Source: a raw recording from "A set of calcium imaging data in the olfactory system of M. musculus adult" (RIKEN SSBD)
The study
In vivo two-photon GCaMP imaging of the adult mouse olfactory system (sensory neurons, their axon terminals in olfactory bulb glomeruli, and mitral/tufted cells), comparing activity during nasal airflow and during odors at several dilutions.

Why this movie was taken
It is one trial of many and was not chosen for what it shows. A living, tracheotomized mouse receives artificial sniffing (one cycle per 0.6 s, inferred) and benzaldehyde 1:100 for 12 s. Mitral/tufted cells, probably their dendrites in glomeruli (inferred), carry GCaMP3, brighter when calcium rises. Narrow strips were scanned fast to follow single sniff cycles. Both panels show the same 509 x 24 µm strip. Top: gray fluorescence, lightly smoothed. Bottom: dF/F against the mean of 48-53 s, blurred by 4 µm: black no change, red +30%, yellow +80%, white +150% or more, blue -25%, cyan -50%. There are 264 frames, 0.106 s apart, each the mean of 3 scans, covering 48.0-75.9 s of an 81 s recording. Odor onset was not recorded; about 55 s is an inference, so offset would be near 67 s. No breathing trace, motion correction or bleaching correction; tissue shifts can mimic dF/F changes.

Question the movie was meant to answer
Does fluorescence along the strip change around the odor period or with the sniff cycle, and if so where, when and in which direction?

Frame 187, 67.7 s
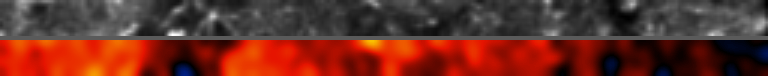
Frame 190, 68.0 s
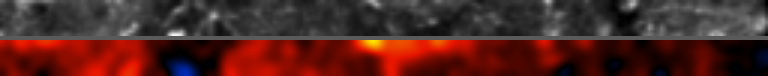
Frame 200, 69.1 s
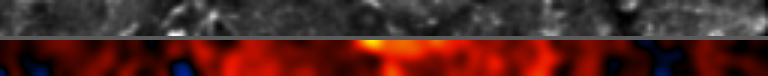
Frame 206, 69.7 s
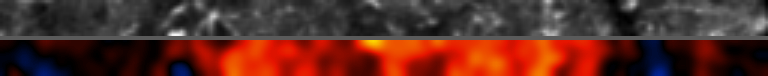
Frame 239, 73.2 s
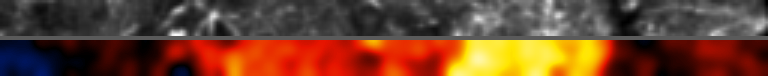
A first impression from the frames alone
Tissue at the bright processes is near baseline or below during odor but becomes sniff-modulated and clearly elevated afterwards. Frames: the close-up area is mixed, from slightly negative to weakly positive, from about 58 to 67 s. It then rises to roughly +15-20% at 67.7 s, +20-25% at 69.1 s and about +25-35% at sniff peaks from 70.3 to 75.1 s, with lower values at 71.0, 73.5 and 75.9 s. The responding zone therefore extends past the old border of the neighbour domain. The notes describe this area only as averaging near baseline. Inference: a population could be inhibited or shunted during odor and rebound when odor leaves, or could respond to offset in a different sniff phase from the gap-bordering domain. The structures shifted earlier, by about 59 s, so a static shift alone does not explain a rise that begins at offset, although further depth drift could contribute.

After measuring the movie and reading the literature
Bright processes overshoot after odor, perhaps after suppression
In a gap between odor-activated areas of a mouse olfactory bulb, two bright nerve-cell processes dim somewhat while benzaldehyde is present and are brighter than before once it is gone (process B in 4 of 4 trials by every measure, process A in 3 of 4 by the strictest), though a change of focus depth could not be tested.

First, what could not be tested: there is no depth measurement, calcium-insensitive channel, blank or second odor, and all four trials share one field.

The strip crosses odor-driven domains separated by dark gaps. Two bright processes, A and B, lie in the left gap; that they are mitral/tufted dendrites is inferred from the label. After the odor both are brighter than before. In the lower panel this is about +24-30% for B and +10-14% for A in 4 of 4 trials (approximate colour decoding), agreeing with the reader. Gray-panel percentages are larger because its black level is raised. By ridge fits over local background, B overshoots in 4 of 4 trials and A in 3 of 4; in trial 6 A only returns to 0.98.

During odor, ridge flux is below baseline in 4 of 4 trials for both (0.43-0.81), while neighbouring domains brighten strongly. In plain regions the dip is small, and for B it is not negative in the blurred panel. Recovery begins within the odor and crosses baseline at 67.3-68.5 s, around inferred offset.

One claim is wrong: the processes were sniff-modulated before the odor, at 13-16% of gray-panel baseline, and keep nearly that size and phase afterwards.

Could display, averaging or motion make it? Averaging three scans and the 4 um blur mix B with its neighbour and hide the dip; they do not create an overshoot. In-plane shifts of up to 1.5 px give ridge peaks of at most 1.02 (B) or 1.13 (A), short of the observed 1.26-1.44, but they could make much of the peak dip. Ridge width shows no consistent broadening. A pure gain should enlarge sniff amplitude after odor; it stays at 0.78-1.10. This is fair evidence for B, weak for A. For the dip the test goes against me: sniff amplitude falls along with the mean, as an optical loss would also give. A repeatable depth shift therefore remains open, and the neighbour's after-response probably adds to B.

My best account is suppression in odor followed by overshoot (about 65%). The mechanism is untested: lateral inhibition and reduced sensory drive look alike here, and glutamate imaging elsewhere favours reduced drive (PMC8059884).

It is ordinary in kind. Odor-inhibited juxtaglomerular neurons with rebound firing at offset in 4 of 7 cells are in print (PMC3578271), as are suppressed M/T glomeruli beside excited ones (PMC11908152). What is left is a possibly tonic overshoot, without growth of the sniff-locked part, in two processes. The source paper could not be retrieved and the record has no text.

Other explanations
1. Tissue motion, mainly repeatable depth shift, about 18%. For: persistent 0.25-0.75 px shifts, blob down 10-18% in trials 7-9, dip with proportionate loss of sniff signal, A in trial 6 has no background-corrected overshoot, blob itself 1.13-1.21 up between late odor and post after registration, partly an edge effect. Against: in-plane range too small for the overshoot, ridge width unchanged, template gain 1.22-1.45 after 69 s once registered, late-odor to post ratio A 1.30-1.44 and B 1.40-1.52 exceeds the blob's.
2. Overlap with the neighbour's after-response, about 12% as main cause; likely contributes to B. For: right domain rises 0.076-0.092 gray units and its edge process meets B. Against: B rises 0.097-0.130; A is about 34 um away, with the left flank unchanged (0.001-0.005).
3. Reduced sensory drive instead of lateral inhibition: same calcium trace, cannot be separated here.
4. Offset response in a different sniff phase: not supported. After odor A and B are within 12 degrees of their pre-odor phase, 4 of 4; during odor they shift by 4-24 degrees. It is the bright domain that turns, by 156-163 degrees between odor and after (its pre-odor modulation is too weak to use).
5. Bleaching or display scaling: cannot make a rise with this sign and time course, but the display black level does inflate gray-panel sizes.

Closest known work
Nearest, PMC3578271 (opened): odor-inhibited juxtaglomerular neurons in mouse bulb in vivo are tonically active, lose calcium in odor and resume at offset; 4 of 7 showed rebound firing above prestimulus level; 11% of responding glomerular regions were INHIBITED, 2% OFF. Same: dip then overshoot near active glomeruli. Differs: somata, synthetic dye, 2 s odor, no artificial sniff, no split of mean from sniff-locked signal.
PMC8059884 (opened passages): suppressive M/T calcium responses nearly always come with suppressed glutamate input; no overshoot in the passages read.
PMC11908152 (opened passages): suppressed M/T glomeruli beside excited ones; no rebound in the passages read.
PMC3610170 (opened passages): apparent offset responses from sniff bursts in awake mice; here the sniff period is fixed at 0.600 s.
Abstract only: PMC6397952 (OFF-like M/T responses to concentration decrements), PMC6597857 (inhalation dynamics under artificial inhalation).
Left as new: at most that the overshoot raises the mean without enlarging the sniff-locked part, in two processes of one field.

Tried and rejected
Emergent sniff modulation and phase change of the processes: rejected. Dark pixels below B, about +90 to +240% after odor: a neighbouring process over a baseline near 0.02, not used. Blob as inert reference: about 1% sniff modulation, but it moves and sits at the strip edge, so imperfect. My first statement that the reader underestimated the size: withdrawn, because the gray panel inflates percentages. My first use of the sniff-amplitude test as firm for both processes and both directions: narrowed, since it does not separate for the dip and is not decisive for A. A full two-dimensional neuropil unmixing was not done.

